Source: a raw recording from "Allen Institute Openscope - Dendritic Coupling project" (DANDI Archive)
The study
Two depths of visual cortex are imaged at once in awake, head-fixed mice free to run on a wheel, to test whether coupling between apical dendrites and cell bodies depends on how well visual input matches predictions. Mice were habituated to Gabor-patch sequences and natural movies, whose patterns were later violated.

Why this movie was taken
It is one of many recordings in the collection, not chosen for what it shows. Female Rbp4-Cre;Camk2a-tTA;Ai93 mouse 698808, 118 days old, posteromedial visual area (PM); GCaMP6f in layer 5 pyramidal neurons, brighter when calcium rises with activity. Left: nominal depth 20 µm, aimed at apical dendrites. Right: 317 µm, aimed at cell bodies. Bright cells can ghost between panels. The 50.11 s clip has 160 frames, each averaging 3 raw frames (9.5 Hz), so brief events are blurred. Images were motion-corrected and denoised; contrast is fixed but separate per panel. No scale. Gabor sequences run throughout (four 0.3 s images, 0.3 s blank, every 1.5 s); surprise sequences at 7.8-10.5 and 34.8-37.5 s. Running speed is 0-1 cm/s.

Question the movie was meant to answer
How does activity in the dendritic and somatic planes behave during regular and surprise sequences, and does it differ between them?

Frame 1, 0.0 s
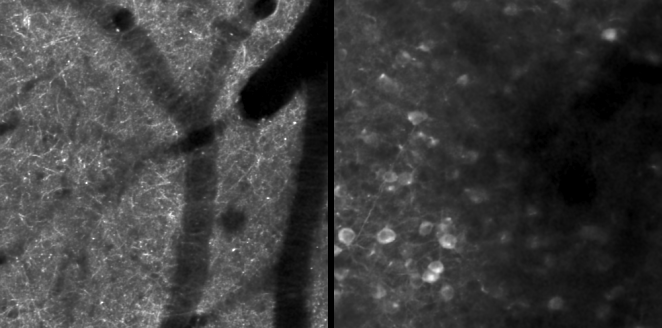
Layer 5 pyramidal neurons in visual area PM link two compartments. Each cell body sends an apical dendrite toward the pia, where its tuft branches in layer 1. From other work, basal dendrites are thought to receive much of the feedforward drive and tufts much of the top-down input. Back-propagating spikes can invade the tuft, and dendritic calcium spikes can promote burst firing, so coupling can run both ways. The experiment asks whether surprising images, in a mouse sitting nearly still, change this exchange. GCaMP6f reports calcium, an indirect and slow readout of spikes and dendritic events.

In the superficial plane, fine processes and bright puncta form a dense mesh, consistent with intermingled tuft branches from many neurons; unlabelled surface vessels cut through it. In the deeper plane, scattered somata appear, several as rings because GCaMP6f is largely excluded from the nucleus, and thin neurites run between them. The deep tissue on the large-vessel side is dim, probably because overlying blood absorbs and scatters light, so few visible cells there need not mean silent cells.

Regular sequences are under way, but one frame cannot separate calcium activity from high expression; this is only a starting reference. Nor can tufts here be assigned to particular somata.

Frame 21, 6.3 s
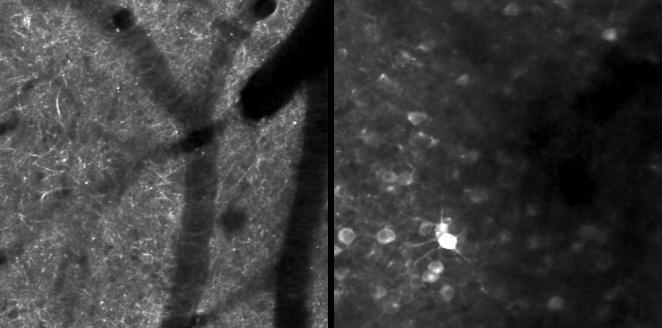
One layer 5 pyramidal neuron has just fired strongly, probably in a burst, while sequences are still regular; the first surprise is 1.5 s away. At rest through 5.7 s, its soma saturates the display by 6.0 s, and calcium reveals several dendrites radiating from it, as expected if spikes back-propagate into proximal branches. The cell body touching it had already fired on its own at 5.0 s; it brightens again at 6.3 s, perhaps partly by spillover light.

Firing is sparse but not wholly independent. At 3.8–4.1 s at least six scattered somata and compact profiles rise within about 0.3 s, two of them in the neighbouring cluster, before a field-edge soma follows at 5.0 s. The ringed cells hold steady, so their brightness is mainly resting signal. The long neurite seen at the start brightened clearly by 0.6 s and again, more weakly, at 1.9 s, then faded, so its earlier visibility was partly calcium.

In layer 1, a cluster of puncta lights at 2.5–3.2 s, corner branches brighten with a compact deep profile at 3.8–4.1 s, and now a long tuft branch and nearby segments appear. The long branch does not match the bright soma's position, arguing against ghosting, but its parent cell is unknown.

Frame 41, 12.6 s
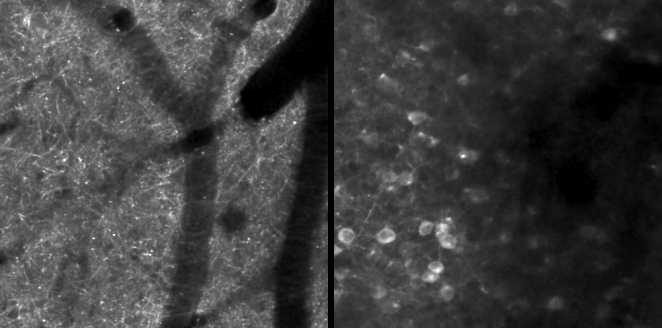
Layer 5 activity stays sparse through the first surprise sequences, with no population-wide response; the deep plane is in fact quieter than in the preceding seconds. The strongly active neuron had lost about two thirds of its signal by 7.2 s as calcium was cleared and GCaMP6f released it, but its tail runs on to about 9.5 s, so that residual glow during surprise is left over from earlier firing.

A compact deep-plane profile flashes at 8.2 s, only 0.4 s into the first surprise sequence. In a closely related design only the fourth image of a sequence was altered (PMC10860604); if that holds here, this flash preceded any violation. A cell on the dim vessel side peaks at 9.8 s, confirming that dim cells there are not necessarily silent, and the soma below the touching cells rises at 10.1 s. After regular sequences resume, another soma peaks at 11.7 s. The cell touching the earlier burster peaks at 12.3 s while that neuron stays low, so this rise is its own, and a long neurite is lighting by 12.6 s.

In layer 1, the long tuft branch faded by 7.2 s; a compact dendritic patch rises at 9.5 s, stays bright from 9.8 to 10.4 s and is fading by 11 s. This could be a local dendritic event or part of a wider one. A faint matching deep spot is probably ghosting, not coupling. These single events cannot establish a surprise effect.

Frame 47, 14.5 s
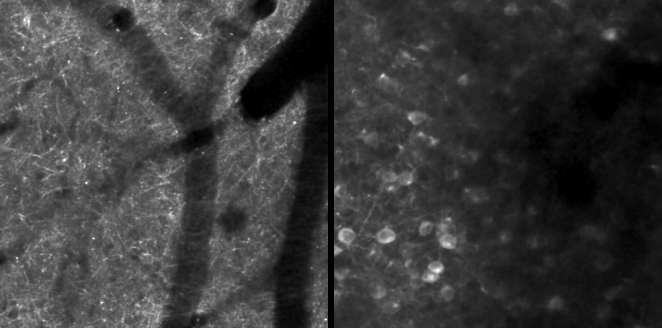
Layer 5 neurons now show their most widespread tuft event so far, during regular sequences about 3 s after the surprise ended. At 13.2 s, several separated layer 1 branches light together, then fade by 13.6 s and are nearly gone by 13.9 s. This synchrony suggests a tuft-wide calcium event in one neuron, or near-coincident events in several. Back-propagating spikes or a dendritic calcium spike could cause it.

In the deep plane, one cluster soma flashes at 12.9 s; one of a pair and a cell farther away rise by 13.2 s. The latter two overlap the tuft event, making them candidates for coupling, but no visible trunk links them to the branches.

The long deep neurite follows, peaking at 13.9 s with finer branches converging beside the steady ringed soma. It is probably a dendrite of a cell at the field edge. Because the tuft has faded by then, this looks like a separate event. By 14.5 s, calcium in most of these structures is near baseline.

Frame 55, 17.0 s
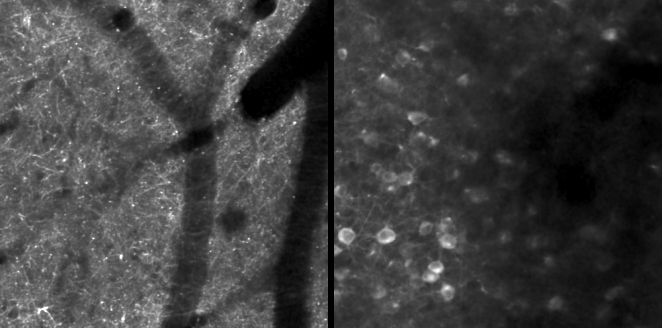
Layer 5 neurons keep taking short, separate turns during regular sequences, still without a population-wide response. The ringed soma at the field edge, steady until now, peaks at 15.8 s, falls by 16.1 s and is near rest by 16.7 s, probably after a brief burst. The long neurite beside it does not brighten with it, which supports its belonging to another cell. No clear tuft event accompanies this soma, but its tuft may lie outside the field, so this is not evidence of uncoupling.

A small cell on the dim side also flashes at 15.8 s. By 16.7 s a small ringed cell beside the steady pair and another at the field edge have risen, and at 17.0 s the soma below the touching cells joins in.

In layer 1, a compact branched dendrite lights abruptly between 16.7 and 17.0 s. It could be a local event or part of a wider tuft event. The late soma overlaps it in time but has no traceable connection, and their positions do not match as ghosts would.

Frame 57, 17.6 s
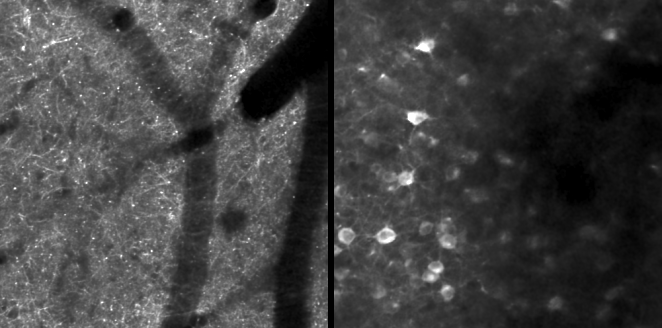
Several layer 5 neurons fire in close succession, the densest group of somatic events so far. The middle cell is bright by 17.3 s and stays high. A second, farther up the field, is rising at 17.3 s and saturates by 17.6 s, just as a third brightens in the row of touching ringed cells. One of the large, usually steady ringed cells and a compact profile farther up also peak at 17.6 s. Calcium outlines proximal dendrites of the strongest cells, consistent with bursts back-propagating into the branches. Shared visual input is likely to contribute: the row cell also rose at 11.7 and 13.2 s, and all three of its events peaked 0.8–0.9 s into a sequence.

Other cells follow different courses: the small ringed cell at the field edge is dimmer by 17.3 s, and the soma below the touching pair peaks at 17.3 s, then declines.

In layer 1, the compact dendrite is still bright at 17.3 s but nearly gone by 17.6 s, while the strongest somata remain high, so it is unlikely simply to mirror their bursts. A separate straight tuft segment lights by 17.3 s and stays up at 17.6 s, the same course as the middle soma. It lies well away from that soma, so it is not a ghost and is a candidate branch of that cell, though no trunk is visible.

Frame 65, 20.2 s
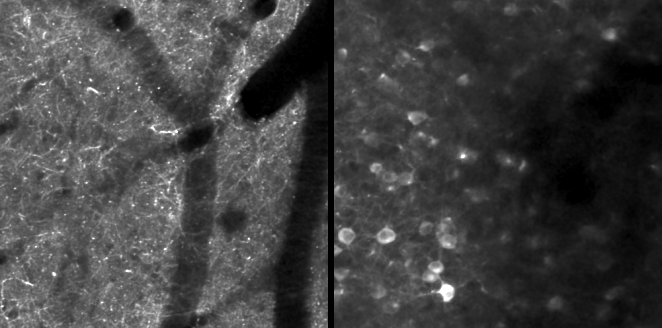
Layer 5 activity passes to new cells and ends in the clearest overlap yet between strong somatic firing and widespread tuft calcium, still during regular sequences. The bursting neurons dim by 18.0 s and approach rest by 18.6 s, as expected when firing stops; the farthest brightens again at 18.9–19.2 s, one cycle after its last event. A field-edge soma fires at 18.3 s, and two dim-side cells rise briefly at 18.0 s.

In layer 1, several separated branches light by 18.9 s and have mostly faded by 19.9 s. A dim-side soma is up at 18.9 s but brighter at 19.2 s as those branches fade: a possible partner, without a visible link. At 19.2 s corner branches light with the same compact deep profile that accompanied them at 3.8–4.1 s.

A small ringed cell rises at 19.9 s. By 20.2 s the soma below the touching pair saturates and its proximal dendrites show, probably from a burst. A small layer 1 spot and a thin branch near the field edge light with it, as that spot did at 4.1, 10.1, 17.3 and 19.5 s, so they probably belong to this cell's tuft. Wider branches light too, together with compact deep spots, possibly apical trunks of deeper neurons cut in cross-section, which may own those branches; 0.3 s between views cannot show which compartment led.

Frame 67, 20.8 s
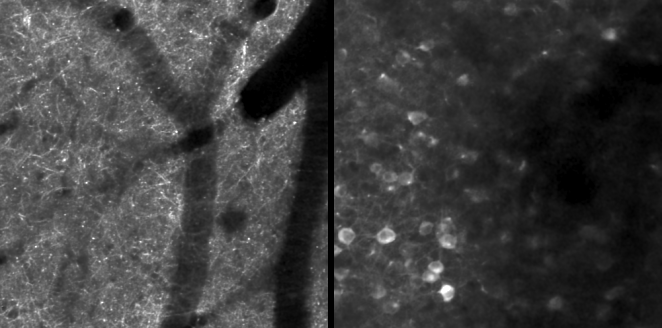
Layer 5 neurons are clearing calcium from the last event, and the compartments recover at different rates. The bursting soma still saturates at 20.5 s and stays bright at 20.8 s although it has begun to fall, while its proximal dendrites have largely faded. Thin processes usually clear calcium faster because of their high surface-to-volume ratio, so this difference need not mean their spiking stopped first.

In layer 1, the widespread branches remain bright at 20.5 s, several a little brighter than at 20.2 s, then drop together to about a quarter or less by 20.8 s. Such shared timing favours one tuft-wide event, or a few near-coincident ones, over independently active branches. The spot and thin branch that accompany the bursting soma are nearly dark by 20.8 s too, well before the soma recovers.

The deep spots differ: the brightest peaks at 20.2 s and is almost gone by 20.8 s, while an elongated profile peaks at 20.5 s, matching the wider branches, and fades more slowly, as a thicker process would. If it is a trunk, it could supply them, but no link is visible. The small ringed cell also dims, and no new strong somatic burst follows.

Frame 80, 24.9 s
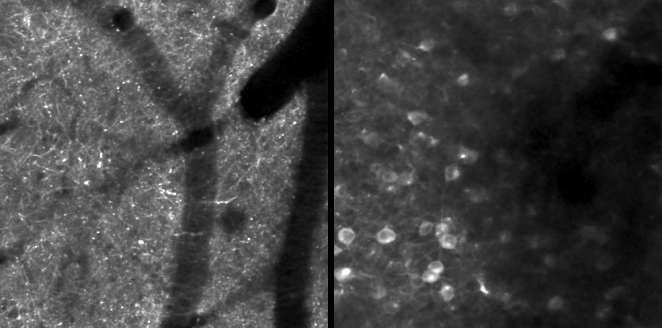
Layer 5 neurons return to brief turns during regular sequences, then show another broad tuft event overlapping with new deep-plane activity. The previous burster has lost most of its signal by 21.4 s, as a compact deep profile, a dim-side profile and a short tuft branch flash together at 21.4–21.7 s. The soma high in the field that was active at 17.6 and 19.2 s saturates at 22.1 s, dims by 22.7 s, brightens again at 23.6 s and is near rest by 24.9 s. All four of its events peak 0.8–0.9 s into a sequence, good evidence that one image drives it, although it misses some cycles. At 23.6 s the lower cell of the touching pair also saturates, and the neuron that burst at 6.3 s begins to fire again.

In layer 1, puncta beside the large vessel light at 22.7 s, and nearby ones at 24.3 s. A small dim-side deep profile brightens both times, making it a candidate partner.

By 24.9 s, separated tuft branches light together with an elongated deep profile, possibly an obliquely cut dendrite, and a field-edge soma that began rising at 24.6 s. Another soma rises modestly. A shared parent or common input could explain this overlap, but no link is traceable.

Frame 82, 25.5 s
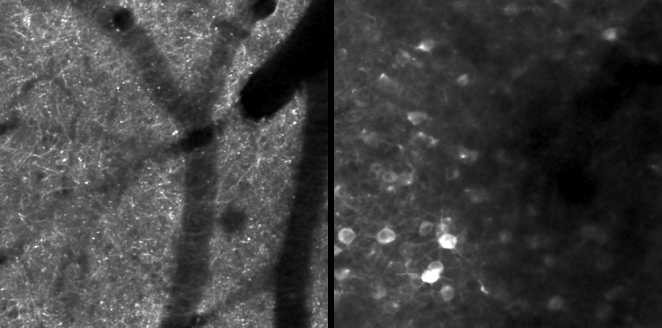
Two layer 5 neurons build up strong activity together as the tuft event dies away, still during regular sequences. The lower cell of the touching pair and the neuron that burst at 6.3 s brighten by 25.2 s and saturate by 25.5 s, with proximal dendrites standing out. This climb suggests repeated spikes adding calcium faster than it is cleared. Most neighbours, including the pair's upper cell, stay steady, arguing against a general brightness change.

The same two cells rose together at 23.6 s. Both times they jump 0.8–0.9 s after a sequence begins, in consecutive cycles, so common input timed to the images is a better explanation than chance, though two cycles alone cannot prove it.

The layer 1 branches are mostly faded by 25.2 s, as is the modestly raised soma, while the field-edge soma falls more gradually. The elongated profile stays bright at 25.2 s, then dims as the two somata peak, so it does not simply follow their bursts. No comparably broad tuft event accompanies the two bursts, but their tufts may lie outside the field.

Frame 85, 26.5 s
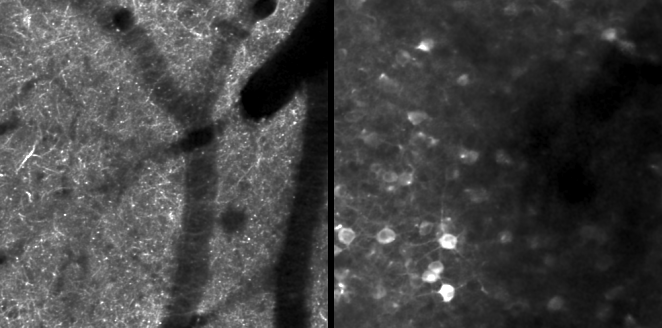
Strong firing in layer 5 passes to another neuron, and the neuron that burst at 6.3 s starts again before it has fully recovered, still during regular sequences. It and the lower cell of the touching pair both dim by 25.8 s as calcium clears. The soma below the pair then jumps to saturation by 26.2 s, with proximal dendrites showing, probably from a burst. By 26.5 s the recovering neuron is bright again, while the lower pair cell stays about half raised without a new peak, so the two no longer rise together. This new rise begins 0.7 s into its sequence, close to the 0.8–0.9 s of the previous two, so three consecutive cycles now support image-locked firing in this neuron. The soma high in the field also rises at 26.2–26.5 s.

In layer 1, the small spot that accompanies the soma below the pair lights with it at 26.2 s. Two other tuft segments light abruptly between 26.2 and 26.5 s, along with compact deep profiles at the field edge, possibly dendrites in cross-section. Because that soma was already saturated, these profiles are the better candidate partners, but no link is traceable.

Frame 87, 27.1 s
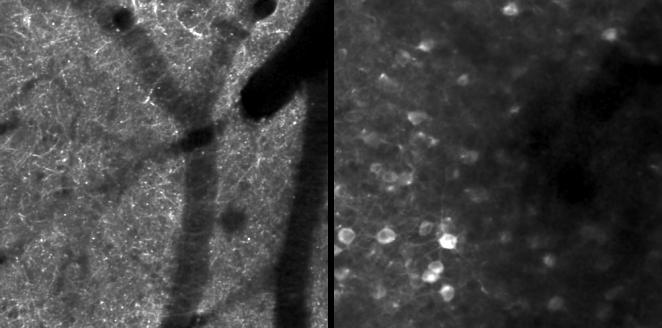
A wide set of layer 1 branches lights up, the broadest tuft event so far, as the neuron that burst at 6.3 s reaches its third peak in three consecutive cycles of regular sequences. Its soma was still climbing at 26.5 s and saturates fully at 26.8 s, when calcium outlines several proximal dendrites. By 27.1 s it is falling and its dendrites fade, while the soma below the pair has dimmed steadily, so their bursts are staggered.

In layer 1, the two earlier segments are mostly gone by 26.8 s. Separated branches between and beside the upper vessels, just beginning to rise at 26.5 s, light fully together then and have partly faded by 27.1 s. This abrupt, shared time course fits a tuft-wide event in one neuron, or near-coincident events in several.

A field-edge soma roughly beneath these branches and a compact dim-side profile also rise by 26.8 s and persist at 27.1 s. They match the branches better than the bursting neuron does, but the field-edge soma also fired at 18.3 s without lighting most of these branches, so it probably does not own all of them. No trunk is traceable. The earlier edge profiles have faded, and a small dim-side cell newly brightens.

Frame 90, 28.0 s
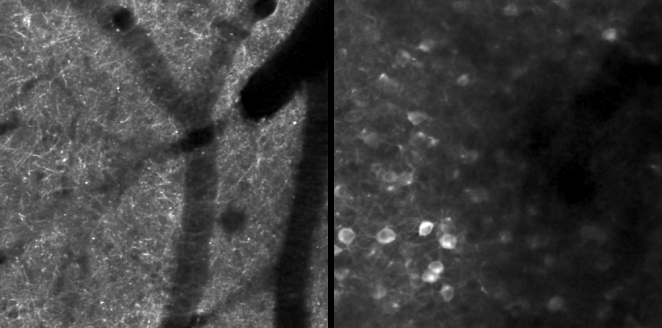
A ringed layer 5 neuron, silent since a brief event at 12.9 s, takes over as its neighbour in the cluster recovers, again during regular sequences. It is still at rest at 27.4 s, bright by 27.7 s and brighter at 28.0 s, with a faint process showing at its edge. The continued climb suggests several spikes rather than one. Both of its events peak 0.6–0.7 s into a sequence, a first hint that it follows one image. The cluster soma beside it declines throughout, and the soma below the touching pair returns toward rest, so spillover cannot explain the new rise.

In layer 1, the separated branches are essentially dark by 27.4 s, and no comparable event accompanies the new burst; its tuft may lie outside the field. The compact dim-side profile fades with the branches, while the field-edge soma dims by 27.4 s and is near rest by 27.7 s. Both remain candidate partners: a soma lagging thin branches is expected from slower clearance. The small dim-side cell outlasts the branches, still raised at 27.4 s and faded by 27.7 s, so its event probably began later.

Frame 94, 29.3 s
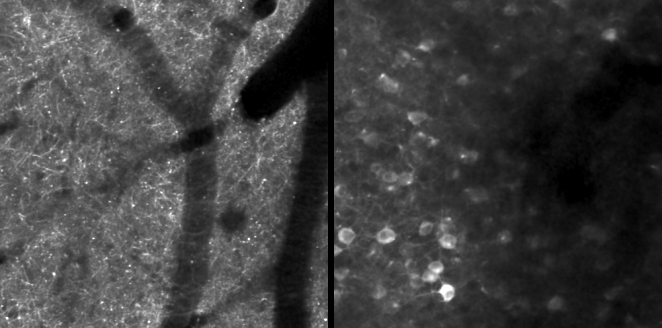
The layer 5 neuron below the touching pair fires strongly again, probably in a burst, still during regular sequences. Its soma is at rest through 28.7 s, rises at 29.0 s and saturates by 29.3 s, with calcium outlining its proximal dendrites. The pair above stays dimmer, so this rise is its own. Counting also its smaller events, most of its peaks fall 0.5–0.8 s into a sequence (4.1, 5.4, 10.1, 11.3, 17.3, 20.5, 24.9, 26.5 and 29.3 s), with one at 19.5 s falling later. This loose preference supports image-driven firing that skips many cycles.

The neuron active at 28.0 s drops sharply by 28.4 s and is near rest by 28.7 s, as expected after a brief burst. By 29.3 s, a soma farther up the field and two small deep profiles also rise modestly.

In layer 1 no long branches light, but the small spot and thin branch near the field edge brighten with the burst, as they did with this soma's earlier strong events. They sit away from the soma's own position, so they are not a ghost of it. This repeated pairing makes them probable tuft processes of this cell, showing that its bursts reach layer 1, though the connecting trunk is not visible.

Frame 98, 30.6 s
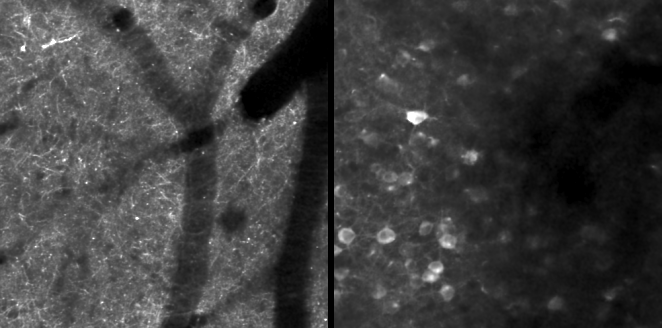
A layer 5 neuron farther up the field fires abruptly as a short layer 1 dendrite lights up, still during regular sequences. Its soma is at rest at 30.3 s and saturates by 30.6 s, with proximal dendrites showing, so this is probably a burst. The bright tuft segment and small spots beside it appear in the same 0.3 s, as does a curved deep neurite near another soma. This is the same segment that lit with the same soma at 17.3–17.6 s. Its position does not match the burster's, so it is not a ghost, and the repeat makes it a probable branch of this neuron. Back-propagating spikes or a dendritic calcium spike could explain it; no trunk is traceable and the order is unresolved.

Meanwhile, the neuron below the touching pair has lost most of its signal by 29.9 s, as expected after firing stops. The soma that rose modestly at 29.3 s brightens by 29.6 s and, after a slight dip, is brightest at 30.6 s, suggesting continued or repeated spiking. A ringed cell in the row and a small deep profile both flash at 29.6 s, without a clear tuft event.

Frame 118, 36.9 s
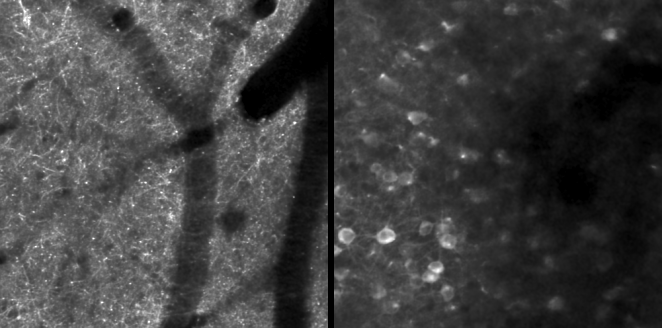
Layer 5 activity stays sparse and sequential into the second surprise period, with no population-wide response. Before it, the 30.6 s burster has dimmed by 31.5 s. At 32.5 s the soma high in the field saturates as several separated layer 1 branches and a compact deep profile flash together: a tuft-wide event in one neuron, or near-coincident events in several. One of the large ringed pair peaks at 33.7 s, and the soma below the touching pair at 34.4 s. A field-edge soma is saturated by 34.4–34.7 s, just before surprise begins, so surprise cannot explain it.

Corner branches of layer 1 peak at 34.7 s, as does an elongated deep profile. During surprise, a compact deep spot beside the soma active at 30.6 s brightens to a peak at 35.9 s, but it had done the same at 34.4 s, before surprise. Short layer 1 segments light with it both times, so it is probably a trunk in cross-section with its own tuft branches. At 36.9 s corner branches and the elongated profile are bright together again, while the field-edge soma is near rest. This repeat, at positions unlike ghosts, makes the profile a stronger partner than that soma, perhaps an oblique trunk. Because both pairings began before surprise, neither can be attributed to prediction violation.

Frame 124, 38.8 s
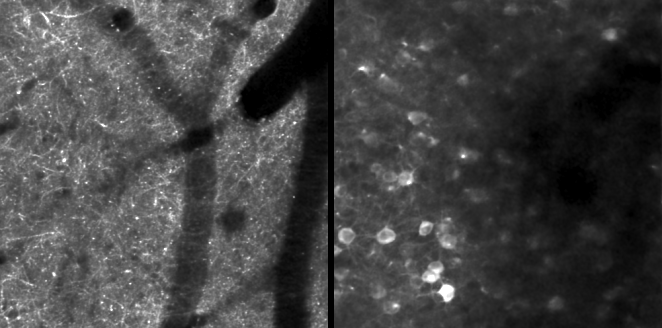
Two layer 5 neurons burst nearly together early in the first regular sequence after the surprise, while most neighbours stay quiet. The corner tuft branches and elongated profile remain bright at 37.2 s and fade together by 37.5 s, strengthening their candidate pairing. A compact deep spot flashes at 37.5 s with tuft segments near the upper vessels, but no link is traceable.

At 38.1 s, the soma below the touching pair and the dim ringed cluster cell active at 12.9 and 28.0 s are still low; both saturate by 38.4 s. The ringed cell is already recovering at 38.8 s, while the lower soma stays saturated and the lower pair cell and the row cell brighten. The timing is familiar: the ringed cell again peaks 0.6 s into a sequence and the row cell about 1 s in, so each probably follows its own image in the sequence.

The small layer 1 spot that accompanies the lower soma lights with it again. A straight tuft segment lights by 38.4 s, then thick corner branches by 38.8 s with a compact deep profile; the same profile and branches were active together at 4.1 and 19.2 s, so they probably share a parent cell. Post-surprise timing in one trial cannot establish a surprise effect.

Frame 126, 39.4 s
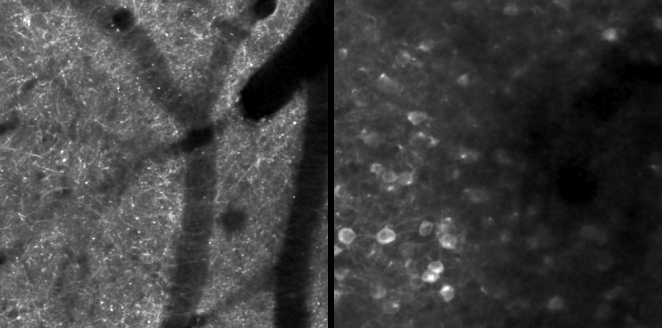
Layer 5 neurons are now mostly clearing calcium. With onsets every 1.5 s from 37.8 s, the next regular sequence begins only at 39.3 s, so the absence of a new strong burst by 39.4 s says little about its effect. The soma below the touching pair is falling by 39.1 s and by 39.4 s shows its ring again. The lower pair cell instead peaks at 39.1 s and only then eases, consistent with its later start or slightly longer firing. The dim ringed cell and the row cell also fall.

In layer 1, the thick corner branches and the straight segments lose most of their signal by 39.1 s, well before the somata recover, as expected for thin processes. The compact deep profile near the field edge, the partner of the corner branches, and the deep spot farther in fade over the same 0.3 s. Their shared timing fits trunks and their branches, although no link can be traced. A small ringed cell in the upper cluster is modestly brighter at 39.1–39.4 s. No new tuft event of comparable strength appears.

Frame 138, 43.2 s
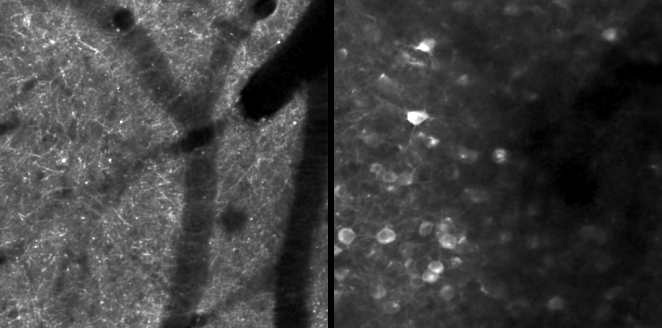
Layer 5 firing keeps passing between a few neurons during regular sequences. The dim ringed cluster cell saturates at 40.0 s and is back near rest by 41 s, a brief burst. It has now been brightest 0.6–0.7 s into a sequence on all four occasions (12.9, 28.0, 38.4 and 40.0 s), the last two in consecutive cycles, which fits locking to one image. It stays silent in most other cycles.

After a lull, a compact deep cell saturates at 41.9 s and fades by 43.2 s, while separated layer 1 branches and a lower deep spot flash and fade by 42.5 s. The deep spot follows the branches more closely than the cell does, and the cell's earlier flash at 8.2 s came without these branches. A small dim-side cell then rises.

By 43.2 s, two upper somata fire strongly, one with processes outlined. A straight tuft segment lights at 42.9 s almost directly over the other. It is not a ghost, because it stayed dark when that soma was brighter at 22.1 and 32.5 s; its parent is unknown. The outlined soma is the 30.6 s burster, yet little of the tuft segment that lit with its bursts at 17.3 and 30.6 s responds now, so strong somatic calcium does not always bring that branch with it.

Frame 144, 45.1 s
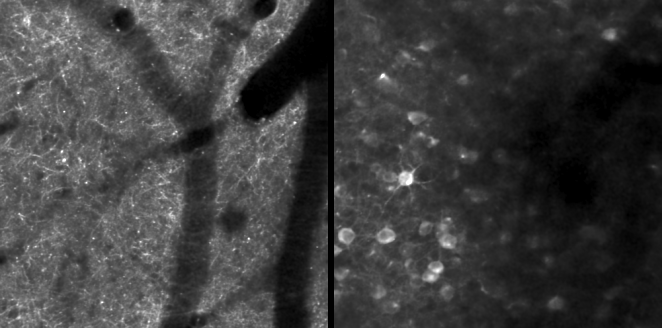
One layer 5 neuron in the row of touching ringed cells fires strongly, probably in a burst, after the upper pair recovers, still during regular sequences. Its soma is at rest through 44.4 s and saturates by 44.8 s, 1.0 s into a sequence and close to the timing of its earlier events, with calcium outlining thin dendrites on several sides; at 45.1 s both remain bright. Its row neighbours keep their dim rings, so the event belongs to this cell. Persistence to 45.1 s could reflect further spikes or slow GCaMP6f decay.

The upper somata and the small ringed cell that had risen nearby lose most of their signal by 44.1 s, and the straight tuft segment fades by 43.5 s.

Corner branches in layer 1 peak at 44.8 s with this burst and are dimming at 45.1 s; one of them also lit with this cell at 38.8 s, though another profile was active then too. They are candidate branches of the row cell, but no trunk is traceable. A compact deep spot flashes at 44.8 s and dims by 45.1 s, while the pointed tip of another profile brightens gradually through 45.1 s. Both could be dendrites of deeper cells.

